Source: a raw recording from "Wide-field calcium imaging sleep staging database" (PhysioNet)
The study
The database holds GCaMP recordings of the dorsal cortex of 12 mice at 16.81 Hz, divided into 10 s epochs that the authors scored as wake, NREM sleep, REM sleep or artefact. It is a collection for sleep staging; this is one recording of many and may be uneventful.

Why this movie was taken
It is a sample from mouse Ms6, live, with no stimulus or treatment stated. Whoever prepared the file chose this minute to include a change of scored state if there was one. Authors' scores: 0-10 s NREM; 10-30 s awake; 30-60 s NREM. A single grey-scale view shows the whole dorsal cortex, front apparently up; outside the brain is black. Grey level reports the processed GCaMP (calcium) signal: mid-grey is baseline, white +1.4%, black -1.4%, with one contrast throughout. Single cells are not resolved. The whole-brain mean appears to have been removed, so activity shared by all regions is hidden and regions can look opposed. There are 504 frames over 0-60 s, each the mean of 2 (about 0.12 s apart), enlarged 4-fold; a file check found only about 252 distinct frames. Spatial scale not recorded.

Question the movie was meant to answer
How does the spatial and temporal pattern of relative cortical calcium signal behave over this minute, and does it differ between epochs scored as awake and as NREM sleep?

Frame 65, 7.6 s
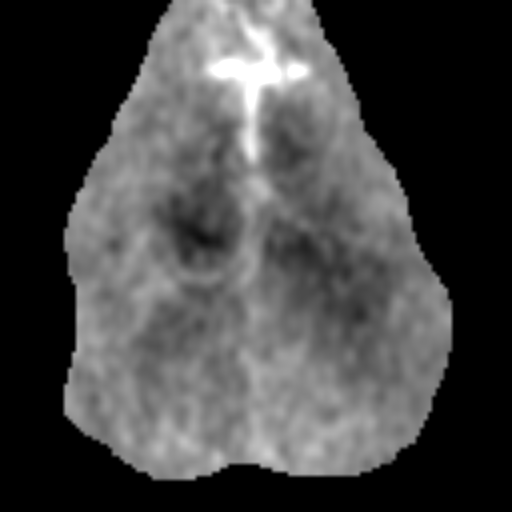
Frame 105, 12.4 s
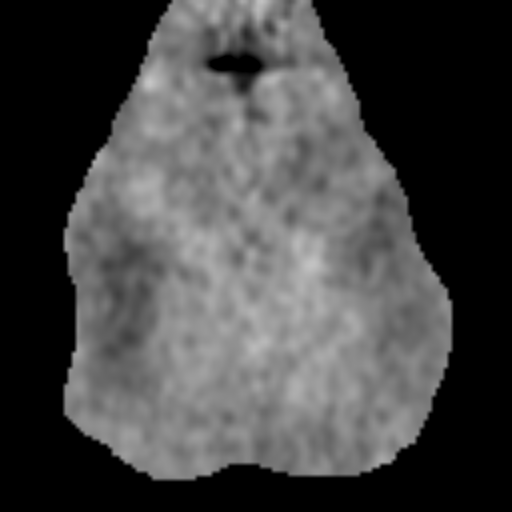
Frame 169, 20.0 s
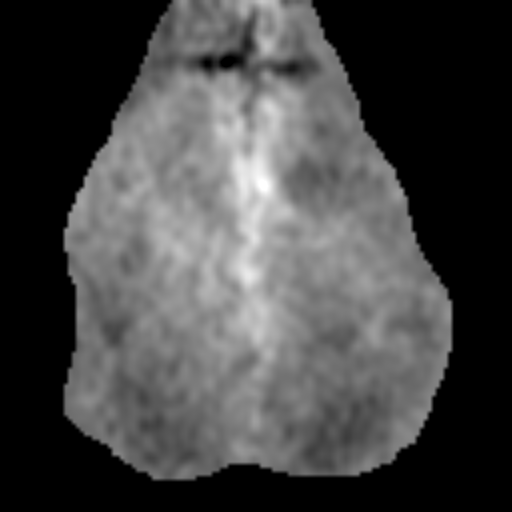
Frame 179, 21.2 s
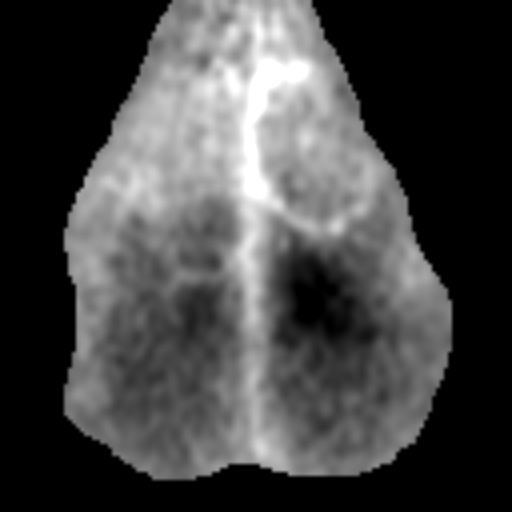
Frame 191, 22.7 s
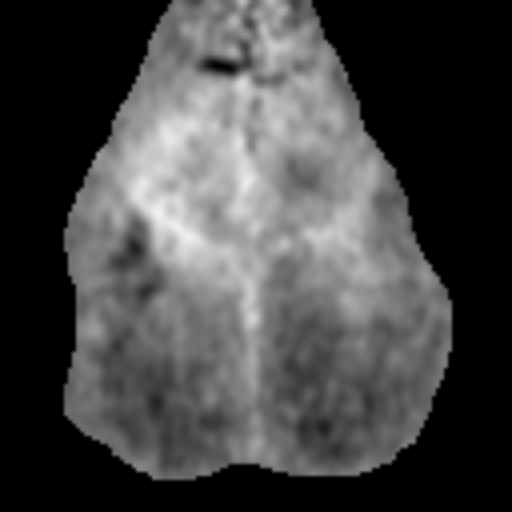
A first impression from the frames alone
Flashes, deepest lows and strongest highs all seem to centre on one small right parietal site. The frames show the compact flash at 53.0 s lying close to the cores of the lows at 21.2, 51.3 and 56.4 s and of the broad high at 47.8 s. The notes place flashes at 0.2, 46.4 and 57.6 s at the same site, but treat the flashes and the right-sided bias as separate puzzles. Inference: one small patch may have unusually high gain in both directions, from a strongly expressing or hyperexcitable group that is silenced deeply in down states and bursts at their end. Locally thin bone or bright indicator would also enlarge both polarities. That would not by itself explain flashes that largely vanish by the next frame. GCaMP usually decays over a few hundred milliseconds, and repeated frames in the file make the true decay time uncertain.

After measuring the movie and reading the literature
Brief flashes repeat at one right-parietal spot
In one recording of one mouse, a spot in the right parietal cortex lit up briefly four to six times in a minute with nothing matching on the left, inside an area that also makes many of that minute's largest upward and downward swings; whether this is nerve-cell activity or an optical fault is not settled.

The cause of these flashes cannot be tested in the files available: the raw fluorescence and reflectance channels, the EEG and any local electrode are missing. What follows separates what is seen from what is guessed.

Seen. In one minute from mouse Ms6, a spot of right parietal cortex brightens abruptly and compactly. The six largest fast compact rises in the interior of the cortex all fall there, in a region of 1.9 % of the area searched. That search used a kernel chosen after seeing the flashes and left out the midline, front and rim; rim events of similar size exist. Other small and medium kernels give the same place, and after allowing for each pixel's own restlessness four of the six still lead, one ties with an event elsewhere and one drops out. The left hemisphere near the mirror position never exceeds 0.42 %, against 1.50 % here. Half of the six events are over in a single 0.12 s frame; others last longer, one with a tail of half a second.

The first reader's co-location holds in the main. Two of the three named lows are centred within two pixels and the third four to five pixels in front, and six of the ten deepest lows and five of the ten strongest highs of the minute lie within five pixels. The high at 47.8 s does not: it peaks 7-11 pixels in front.

The single-patch explanation fares less well. The site's swings relative to its surround are no larger than at its mirror. The right-sided excess is wider, 1.27-1.77 by state in four recordings of this mouse, though in one, fc1, it disappears if the best nearby left pixel is used. Low pixel noise suggests brighter optics, which is inference. Clear flashes appear in one of the four recordings, so steady brightness is a poor account of them.

All six events fell in scored NREM (p = 0.09). Pooled over four recordings, rises above 0.7 % number 7 in 100 s of NREM and none in 140 s of wake and REM, but six of the seven come from one recording.

Inferred. Brief synchronous local discharge is my leading reading, at about 40 %; ordinary bursts and a fixed optical or correction fault follow at about 25 % each. Known GCaMP-line interictal events (PMC5604087) are much larger and nearly always bilateral; what remains new is a weak, small, one-sided case in one mouse. Raw channels and EEG aligned to these times would decide.

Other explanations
Normal local up-state onset or burst in a high-amplitude area: about 25 %. Preceding second at 278, 339, 390, 445 and 484 averages -0.24 against 0.03 for time-shifted controls, p = 0.09, so a preceding low is neither shown nor excluded.
Optical or processing fault fixed to the skull (glint, bubble, single-frame failure of haemodynamic correction): about 25 %. Fits the fixed place, one-frame rise, and three events lasting one frame. Against: tails in three events, no vessel or edge pattern, no flash during the 20 s awake; but the SD excess at the site does persist awake, so waking does not exclude it.
Static gain alone (bright indicator, thin bone): about 10 % for the flashes. Low noise fits brightness, but the site exceeds the mirror 3.6-fold in peak rise (1.50 against 0.42) and only about 1.4-1.5-fold in SD, and four flashes survive normalising to local fluctuation.
Random camera event: rejected for the four firm flashes (same place, about 12 px wide).

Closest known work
Nearest opened: PMC5604087 (passages), interictal-like events in GCaMP6 mice. Same: brief, stereotyped, about 0.1-0.5 Hz, widefield. Differs: above 10 % dF/F, large areas, nearly always bilaterally symmetric, shown with LFP; Thy1 line GP4.3 0 of 2. Left as new: a small, one-sided site of 1-2 % in a mouse of a sleep-staging set; Ms6 genotype is not stated in the record.
PMC5550430 (passages): picrotoxin foci in V1, brief local events from a fixed start point. Differs: drug-induced, awake, far larger, median 0.5 s, homotopic lobes.
PMC5223162 (not opened; abstract): induced focal spikes, anaesthetised. PMC13231451 (not opened; abstract): human interictal discharges increase with deeper NREM.

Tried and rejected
Repeated frames (none). Special small-patch gain (surround slope not above mirror). Rebound after a low (p = 0.09, unresolved). NREM restriction (0.09 in this movie; pooled counts driven by one recording). 47.8 s high on the site (no). Skewness map did not single out the site. Repeat in fc9 and fc1: none; rise kurtosis there ordinary (ranks 0.35, 0.74). fc1 broad SD at the site is ordinary (rank 0.41) and its correlation with the mirror is near zero when awake.
PROCESSING. Two-frame averaging blurs time and can make a single-sample event look like one frame. Contrast clipping at 1.4 % limits peak values. Global-mean removal can deepen lows and make regions look opposed, but cannot create a compact local bright spot. Upstream haemodynamic correction could create one if a reflectance channel failed locally; not testable here. The minute was chosen for a state change, not for flashes, but it is one excerpt per recording.
CORRECTED from my first version: mirror bias '1.4-1.8 in every state', fast-fluctuation rank '0.99 or above' (fc9 NREM is 0.979), a search called blind, and waking used as evidence against an artefact.

